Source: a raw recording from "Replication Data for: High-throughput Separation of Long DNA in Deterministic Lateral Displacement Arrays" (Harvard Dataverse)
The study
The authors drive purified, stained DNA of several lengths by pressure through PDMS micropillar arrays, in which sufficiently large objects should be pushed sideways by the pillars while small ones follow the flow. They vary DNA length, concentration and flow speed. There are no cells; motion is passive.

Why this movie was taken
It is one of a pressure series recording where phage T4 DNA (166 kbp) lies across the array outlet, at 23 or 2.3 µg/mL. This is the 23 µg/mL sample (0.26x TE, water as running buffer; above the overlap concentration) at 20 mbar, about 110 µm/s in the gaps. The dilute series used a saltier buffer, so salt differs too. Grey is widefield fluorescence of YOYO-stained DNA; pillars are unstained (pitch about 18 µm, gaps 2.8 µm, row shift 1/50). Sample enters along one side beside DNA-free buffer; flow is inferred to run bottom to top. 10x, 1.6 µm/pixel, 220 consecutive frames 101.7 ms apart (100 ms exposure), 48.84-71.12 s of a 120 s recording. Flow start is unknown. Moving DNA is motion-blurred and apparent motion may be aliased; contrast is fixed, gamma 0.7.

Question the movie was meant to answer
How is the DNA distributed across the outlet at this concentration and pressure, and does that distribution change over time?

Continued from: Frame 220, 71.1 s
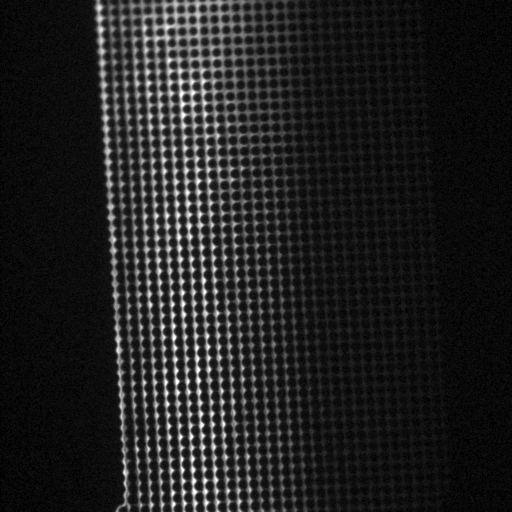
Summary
Pressure drives crowded T4 DNA through a pillar array. Relaxed coils should exceed the critical size and be bumped sideways, while stretched or entangled coils may behave differently; the movie shows where they end up, not the sorting itself. From 48.8 to 71.1 s, DNA filled the wall lane, thinned over the next few lanes, peaked about seven lanes inward and faded by mid-array. DNA crossed the view in roughly 13 s in the thin lanes and 16 s in the peak lanes, so the profile outlasted about 1.4-1.7 passages and resupply probably sustained it.

Within it, DNA-rich and DNA-poor portions travelled downstream throughout, at about 65 µm/s in the upstream half. That is below the nominal gap speed, as expected because pores widen between gaps. Upstream, DNA lay mainly in streamwise lanes; beyond an oblique border it also bridged the spaces between successive pillars, and there the peak lanes slowed progressively to 30-45 µm/s. Portions entering this stretch crept and piled up, making crowded patches around 56.7-60.2 and 64.8-69.4 s that later left. The border wavered by a pillar or two without sustained advance.

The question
DNA exits as a broad, uneven distribution on one side of the array: a filled wall lane, thin neighbouring lanes, a peak several lanes inward, and little beyond mid-array. The frames at 48.8, 54.6, 59.6, 64.8 and 71.1 s all show this profile; its centre stays within about a tenth of a lane, while single lanes fluctuate by several percent. The movie answers clearly for the overall shape and its stability over 22 s. It answers partly for amounts, because brightness is not concentration; lanes look about 30% brighter downstream, roughly as slower passage of the same DNA would give. Some of the faint far-half signal moves downstream lane by lane, so it includes real DNA. A steady profile cannot show slower drift, exclude balanced sideways exchange, separate salt from concentration, or say how much bumping occurred without the inlet profile.

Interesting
1. DNA occupies the wall lane and an inward peak, separated by thinner lanes. In a dilute T4 recording at the same listed pressure, the wall lane is empty and DNA starts about five lanes inward, but the buffer there is saltier. Two transport modes, altered flow beside the wall, or the entry profile could explain the wall lane. The pattern is clear; its cause is uncertain. Imaging successive positions from the inlet, with sparse differently labelled T4 as tracer, would test this.

2. DNA slows and bridges successive pillars beyond a border that stays in place while DNA crosses it. The dilute sample keeps to lanes at about 55-70 µm/s all the way to the exit, so the pillars alone do not cause this, and uneven focus could not slow moving DNA. Crowding with elastic flow, coil relaxation or low salt could. Related concentrated-DNA flows form DNA-depleted zones around pillars, and DNA-filled vortices at stronger flow (PMC10603618). The slowing is clear, its mechanism a guess. Tracer beads, pressure steps and salt-matched samples would test it.

3. Crowded patches form where arriving DNA meets slower DNA, and they last for seconds. Slow passage is measured; whether coils exchange with fluid behind pillars, cross between lanes or cluster is not. Short-exposure, high-magnification tracking of sparse labelled molecules, or bleaching a patch and timing its recovery, would distinguish them.

